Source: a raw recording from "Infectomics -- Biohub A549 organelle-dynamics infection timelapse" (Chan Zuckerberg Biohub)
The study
Live A549 human lung adenocarcinoma cells carrying fluorescent reporters are filmed in 3D over time on Mantis, a combined label-free and light-sheet microscope. With this marker the archive holds Zika virus infection at MOI 5 (30 fields, five wells) and an uninfected control (6 fields, one well).

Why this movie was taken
It is one field of a collection made to record organelle dynamics during infection; nobody chose it for what it shows. Cells received Zika virus at MOI 5. Left panel: fluorescence, green = TOMM20 (mitochondria), magenta = pAL17 (viral infection reporter). From general knowledge, not the record, flavivirus sensors of this kind are anchored in the endoplasmic reticulum and move into the nucleus once the viral protease cuts them. Right panel: label-free phase of the same field, one plane. 61 frames, 30 min apart, 5 to 35 h after infection, taking the archive's 'hours post perturbation' as the first frame; 0.227 µm per pixel. Fluorescence is a projection that may miss part of the cells' depth, shown at gamma 0.7 with fixed contrast; the brightest parts can saturate. Bleaching, drift and focus are uncorrected. Fields of one well can overlap.

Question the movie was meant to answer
Do the mitochondria, the reporter's brightness and location, and the cells' shape and number change over this period, and if so when and in which cells?

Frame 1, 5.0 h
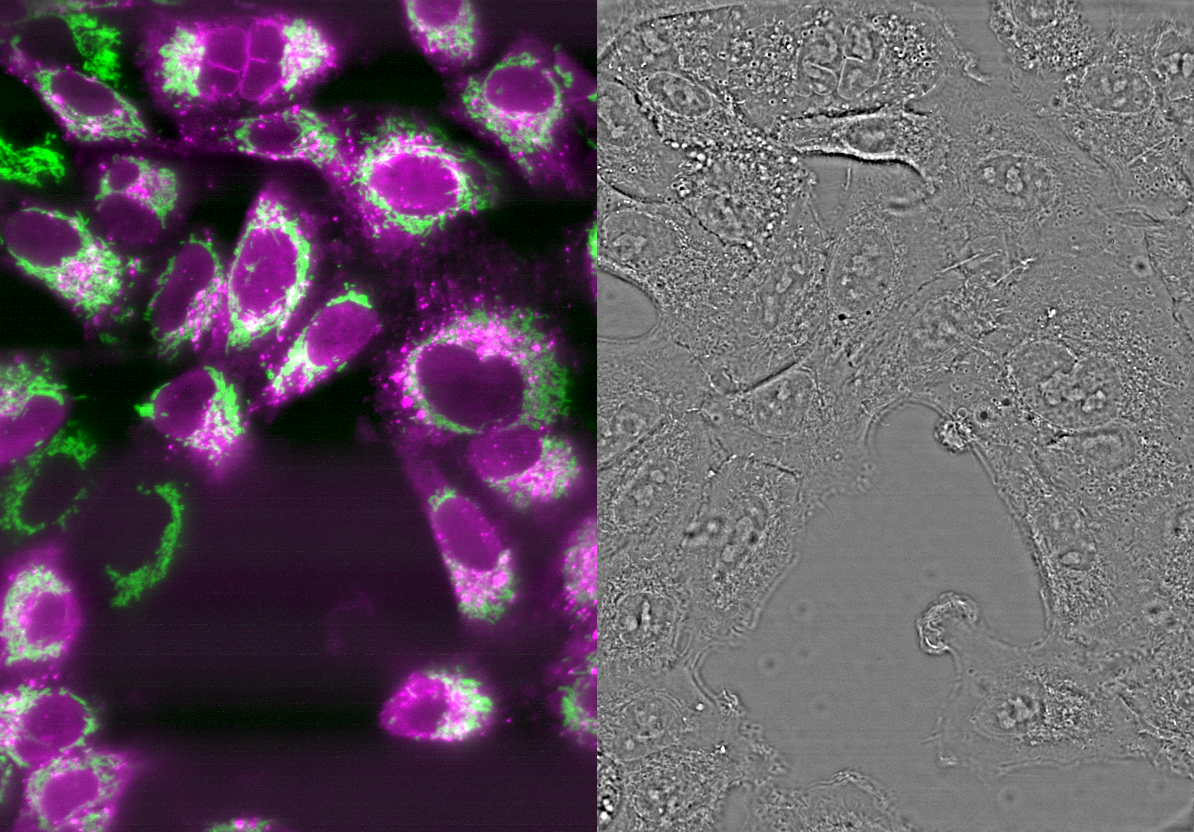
These A549 lung epithelial cells carry two reporters: TOMM20, an outer-membrane import receptor that outlines mitochondria, and pAL17, which reports infection. After Zika virus enters, its RNA is translated at the endoplasmic reticulum, where NS2B-NS3 protease cuts the viral polyprotein and membranes are remodelled into replication sites. If pAL17 works like other flavivirus sensors, that protease would also free it from the ER to enter the nucleus. The movie can therefore test whether reporter relocation precedes changes in mitochondria or cell survival, and in which cells.

At 5 h the cells look healthy: they are spread and attached, with distinct nuclei and nucleoli in phase, around a cell-free gap into which neighbours extend thin lamellae. Their mitochondria form threads and dense networks around the nucleus, often massed on one side. Most cells hold pAL17 in a perinuclear, partly punctate pool, but many nuclei already carry a moderate diffuse signal. This early it is probably baseline leakage or out-of-focus light rather than cleavage, so infection has to be judged by change within each cell. A few cells show mitochondria but almost no pAL17 and cannot report infection reliably. One cell near the top has a partitioned or multiple nucleus, and another has a large, indented one, variation already present at the start.

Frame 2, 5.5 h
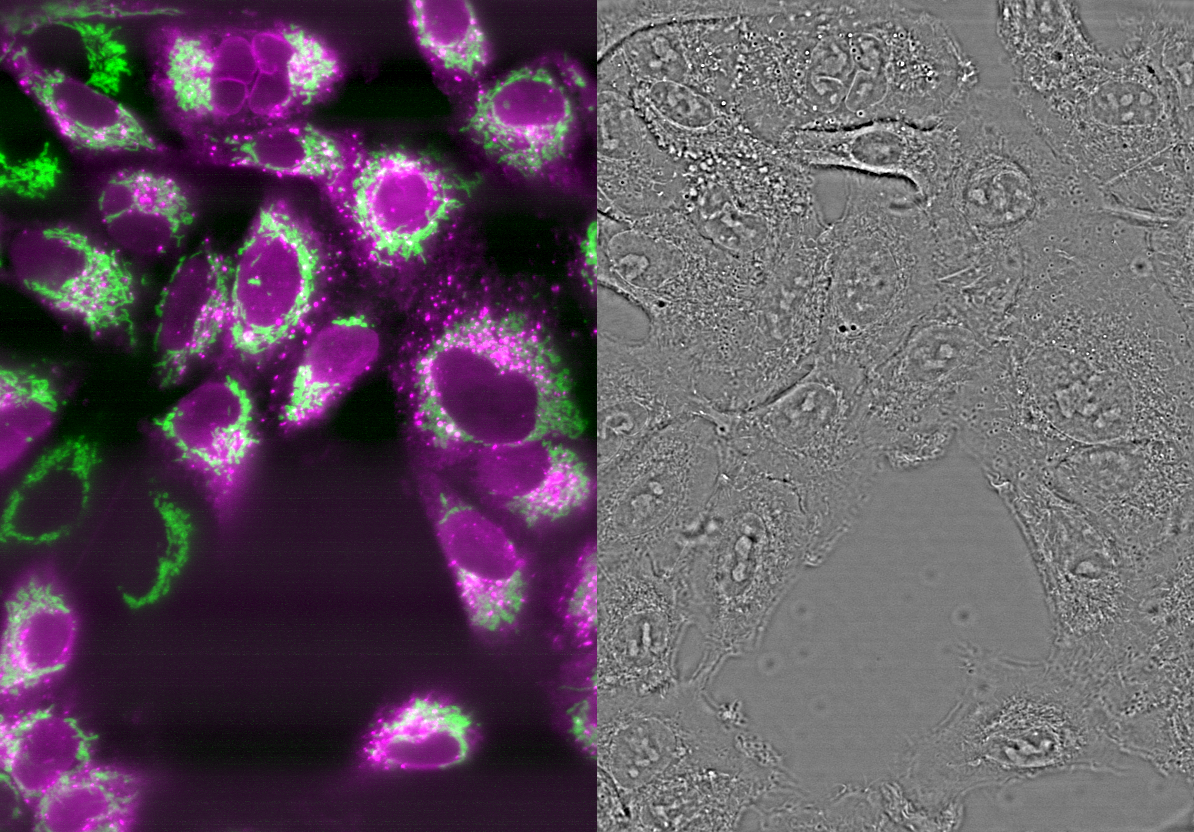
The cells are still behaving like motile, healthy epithelium, with no clear sign of viral protease activity: pAL17 does not shift consistently from the perinuclear pool into nuclei, and the mitochondria remain threads and networks. At the upper end of the gap, cell margins have advanced, with a ruffled edge now sitting in formerly open space. Such spreading is usually driven by actin polymerization. The isolated cell below has lost its curled ruffle and now holds its mitochondria in a cap over one side of its nucleus, probably because its shape and polarity changed as it moved.

The upper-right cell with the ring of mitochondria changed most: its nuclear profile became smaller and rounder, and the ring closed in around it. Partial rounding, perhaps before division, or a change in spread or nuclear tilt could explain this; infection is not needed. The pAL17 puncta look crisper in several cells. They may be vesicles or reporter aggregates, but a small focus shift could also sharpen them.

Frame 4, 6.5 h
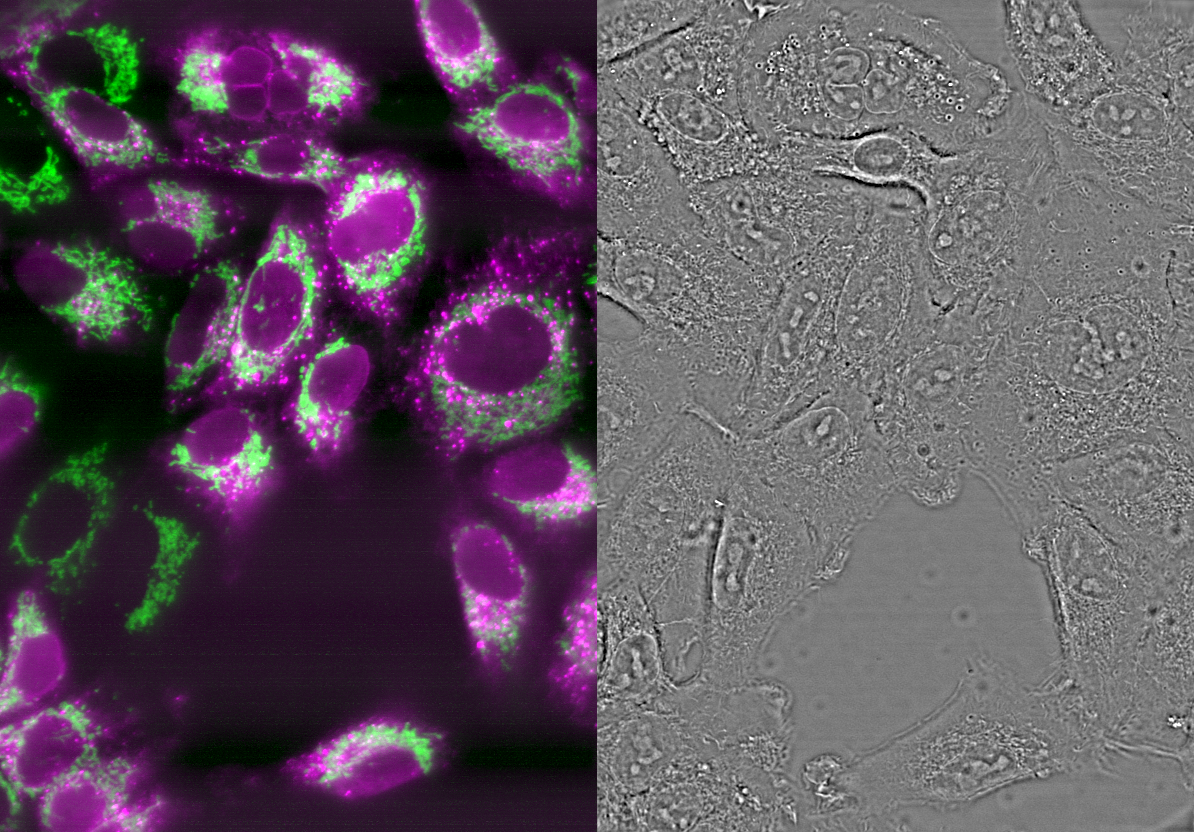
The cells keep crawling and reshaping, still with no convincing pAL17 move into nuclei. The ring cell near the top has flattened again: its round nucleus became a broad oval and the tight mitochondrial ring opened into thick masses on either side. It did not divide, so the compact shape at 5.5 h was a passing change in spreading or orientation rather than the approach to mitosis suggested earlier.

The isolated cell below has elongated and sent a broad lamella along the lower side of the gap, its nucleus shifting the same way. The ruffled edge at the top of the gap also advanced, probably by actin-driven protrusion.

In the large cell, mitochondria now sit mainly below the nucleus, while pAL17 puncta look larger and more separate above and beside it, and the nuclear indentation has become shallower. Cytoskeletal transport and polarity changes could explain this. The puncta may be vesicular or aggregated reporter; they are not evidence of cleavage. Its mitochondria still form fine threads.

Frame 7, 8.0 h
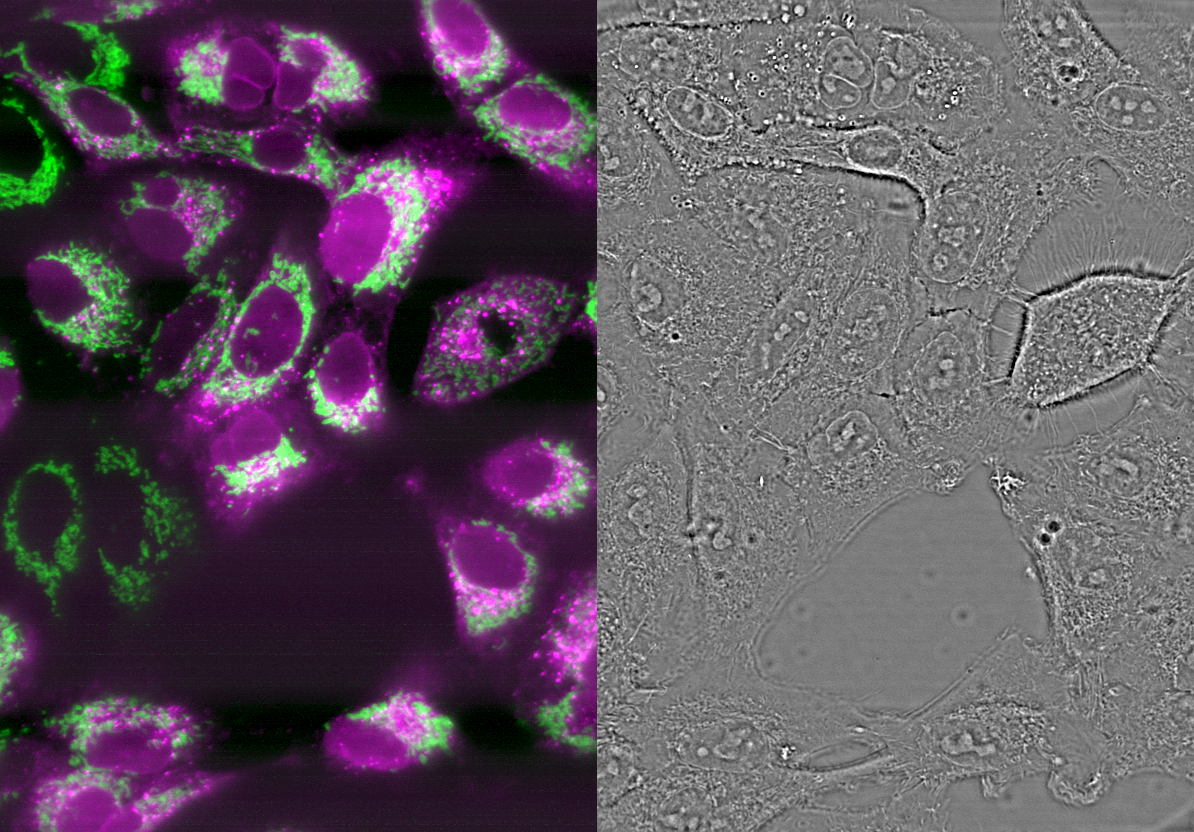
The large cell with the indented nucleus has entered mitosis. Its nucleus became smoother and more oval by 7.0 h. By 7.5 h the nuclear outline and nucleoli were gone in phase, the diffuse nuclear pAL17 had dropped, and a star-shaped pAL17 cluster pushed into the former nuclear area. This fits nuclear envelope breakdown, with soluble reporter mixing into the cytoplasm and membranes or vesicles gathering, probably at a centrosome. By 8.0 h the cell has pulled in its margins, leaving taut retraction fibres attached to the substrate and neighbours. Its mitochondria are now scattered short threads around a shrinking dark core, probably condensed chromosomes that exclude both reporters. Dispersing mitochondria helps share them between daughters. The lack of blebbing argues against death.

The former ring cell has massed its mitochondria and pAL17 puncta on one side of its nucleus, probably repolarizing, and cells along the lower edge keep spreading into the gap. No other nucleus shows a convincing pAL17 rise, so protease activity remains undetected.

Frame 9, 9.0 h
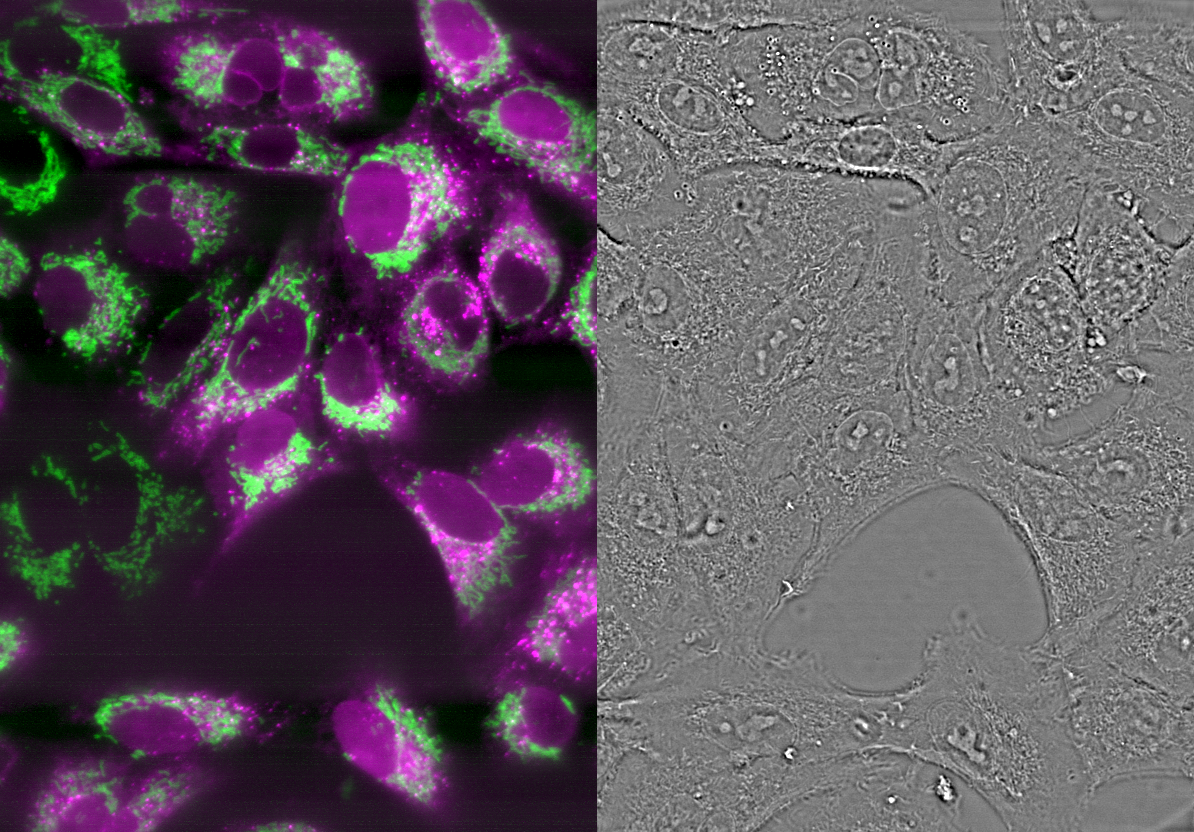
The mitotic cell has completed chromosome separation and furrowing, and its two daughters are already spreading, which confirms division rather than death. Furrow ingression was well advanced by 8.5 h: two small rounded daughters were joined by a narrow waist packed with pAL17 puncta. That is about an hour after the nuclear outline disappeared, so the division machinery was working at normal speed. Both daughters inherited scattered mitochondria, which by 9.0 h are gathering around their nuclei.

Both now have smooth nuclear areas with moderate diffuse pAL17, fitting re-formed envelopes that trap or import soluble reporter. This refilling after mitosis is not evidence of viral protease. The puncta remain abundant near the shared border, and in one daughter a cluster appears to press into or overlie the nucleus, probably left from the midzone. Final abscission cannot be judged.

Around the gap, neighbours have joined across its upper tip, and a lamella bulges in from below. The upper-right pair of cells gives the first hint of reporter relocation: their nuclear pAL17 has grown by half to nearly double since 6.5 h while the perinuclear pool has thinned. Early protease cleavage would do this, but the change must persist to exclude focus or thickness.

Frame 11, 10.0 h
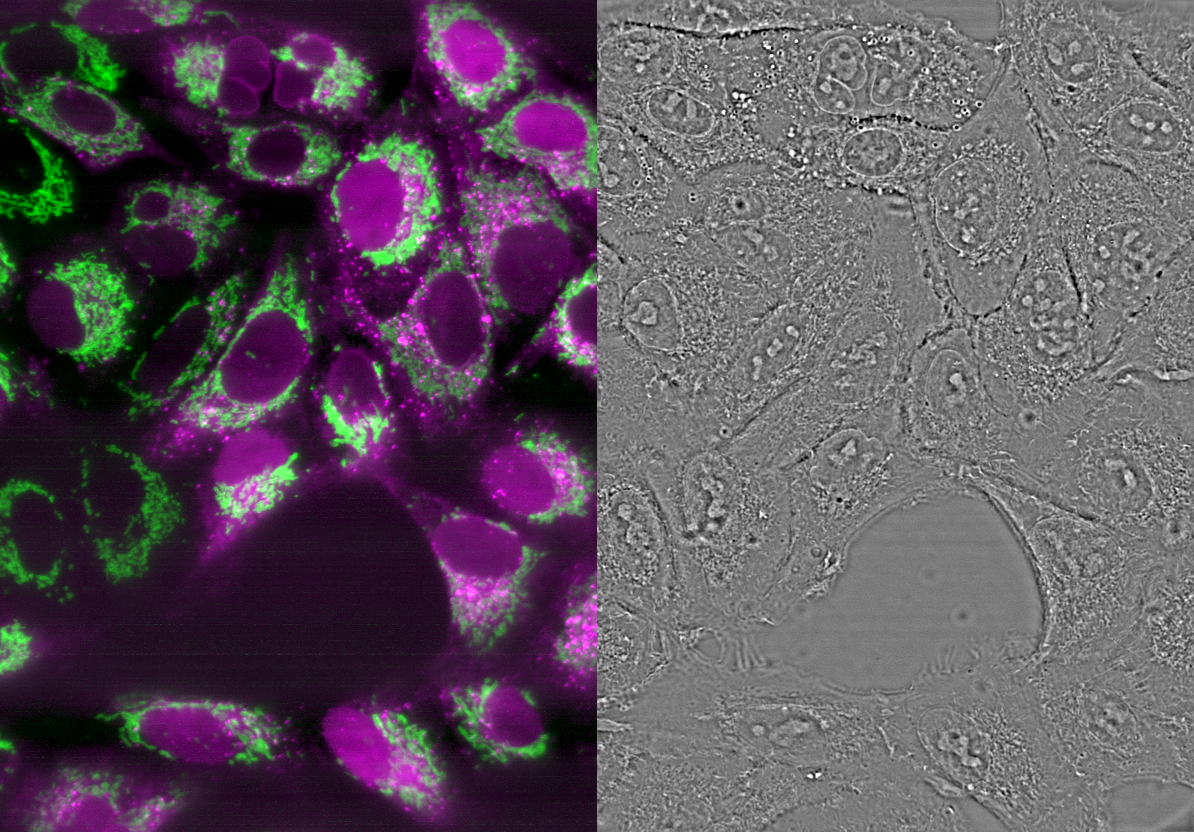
The two daughters are completing their return to interphase. They have flattened and nearly regained neighbouring cells' spread, their nuclei have enlarged, and several irregular nucleoli now stand out in phase, which fits resumed ribosomal RNA synthesis. Their mitochondria have spread from tight perinuclear rims into broader networks, probably along re-formed microtubules. The pAL17 cluster over one daughter's nucleus thinned by 9.5 h and had cleared by 10.0 h, its puncta now scattered through the cytoplasm. That favours vesicular or aggregated midzone material lying over the nucleus rather than inside it. Both nuclei keep only moderate diffuse pAL17, still below the perinuclear pool.

The gap edge advances and retreats rather than closing steadily. The lamella from below became a ruffle by 9.5 h and had withdrawn by 10.0 h, leaving fine spikes that could be retraction fibres or filopodia, while the margin opposite the gap-lining cell moved inward. That cell slid along the gap, parting its nucleus from its neighbour's.

In the upper-right pair pAL17 keeps moving into the nucleus, which now outshines the perinuclear pool about 1.6-fold. In uninfected cells filmed in parallel the nucleus holds only about half as much as the pool, so these two are probably the first cells with active viral protease.

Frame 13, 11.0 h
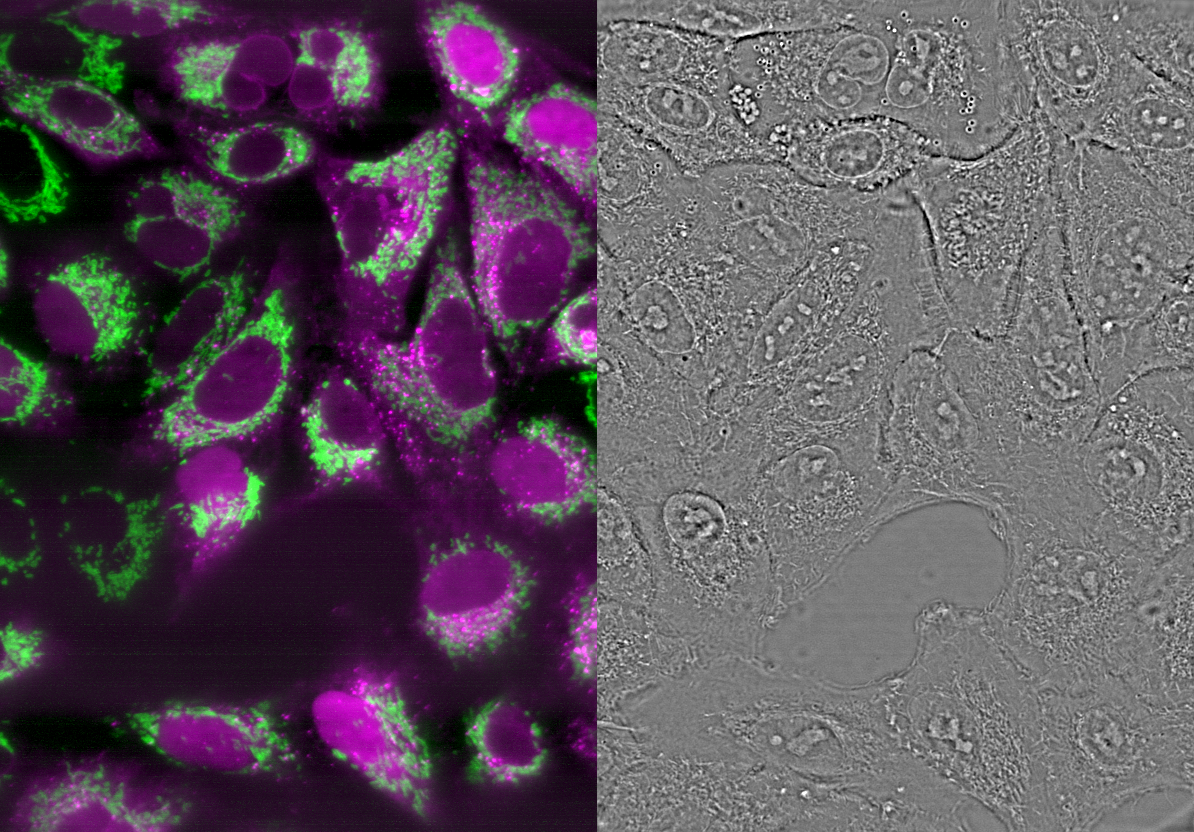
The former ring cell has now entered mitosis, about five hours after the transient rounding that was first mistaken for it. At 10.5 h it still had a smooth nucleus filled with pAL17. By 11.0 h the nuclear outline and nucleoli are gone in phase, pAL17 has dropped sharply there and spread through the cytoplasm, and puncta and mitochondria have moved into the former nuclear area. As in the first division, this fits nuclear envelope breakdown releasing soluble reporter; the remaining dark zone is probably chromatin.

Left of the gap, a cell with almost no pAL17 has a smaller, rounder, sharply outlined nucleus, perhaps from contraction or approaching mitosis.

The relocation of pAL17 strengthens. In the upper-right pair the nucleus now carries at least twice the perinuclear signal, after rising in nearly every frame since about 9 h, too steady for a focus change. The once isolated cell below the gap has begun the same shift: its nucleus has gained about half again since 9 h and now just exceeds its pool. Release from the ER by viral protease is the likeliest cause, and the cells are not synchronous. That lower cell ruffled into the gap at 10.5 h and now holds a lobed lamella there, while the neighbouring margin has lost its taut edge and spread.

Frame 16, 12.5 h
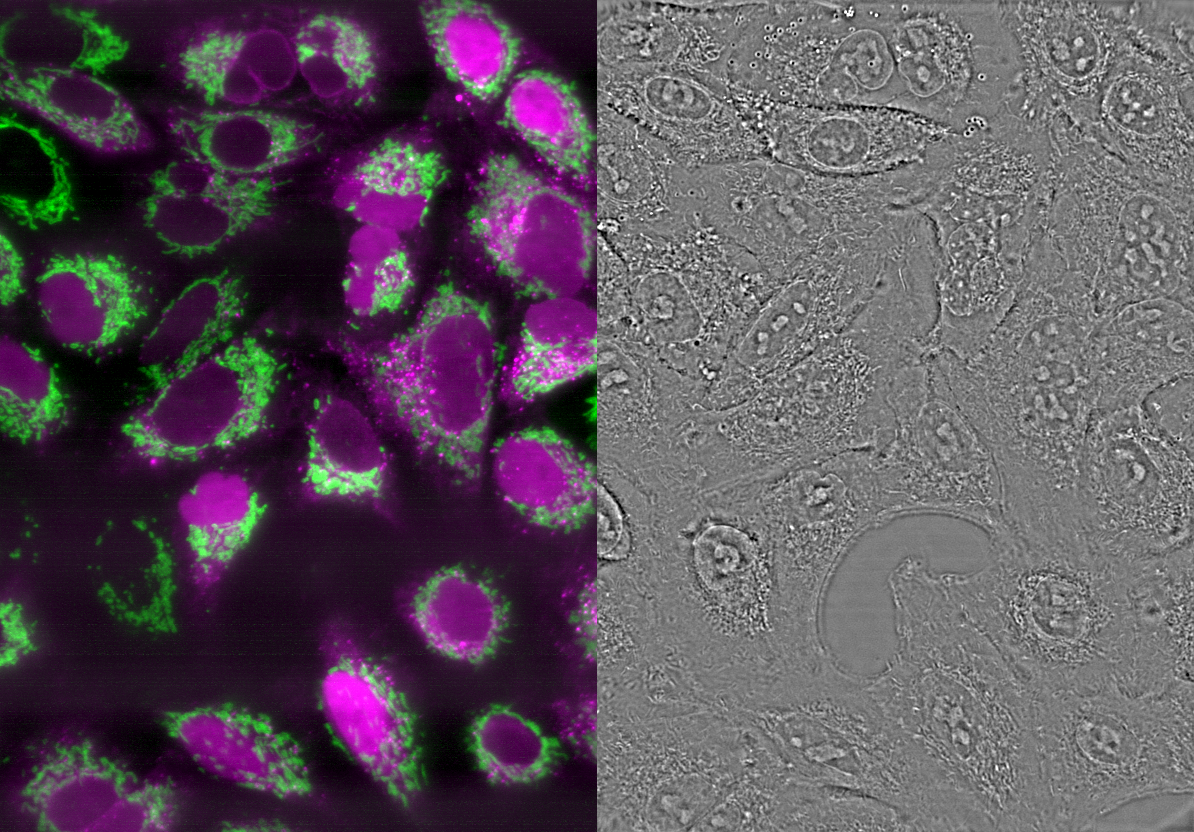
The former ring cell completes division. By 11.5 h it has rounded up on retraction fibres, with its mitochondria broken into short pieces throughout the cytoplasm. By 12.0 h two daughters have pAL17-filled nuclei, so chromosome separation and furrowing fell between these frames. By 12.5 h both have flattened, with their lobed nuclei side by side and most mitochondria massed on one side of each. Their fast nuclear filling shows that much of the mother's reporter was already soluble.

The three cells with bright nuclei keep gaining: nuclear pAL17 is now two to three times the perinuclear signal, and the pool has thinned. The cell right of the gap and its upper neighbour, and the gap-apex cell with the lobed nucleus, follow at roughly 1.5 to 2 times. Loss from the ER pool with nuclear gain is what viral protease would produce. Bleaching thins the pool in uninfected cells too, so the nuclear gain is the telling part. Mitochondria remain threads and short rods around the nucleus, so the shift comes before any clear mitochondrial change.

The low-pAL17 cell left of the gap keeps its compact nucleus and nucleoli, so mitosis has not begun. The gap narrows as its left margin advances.

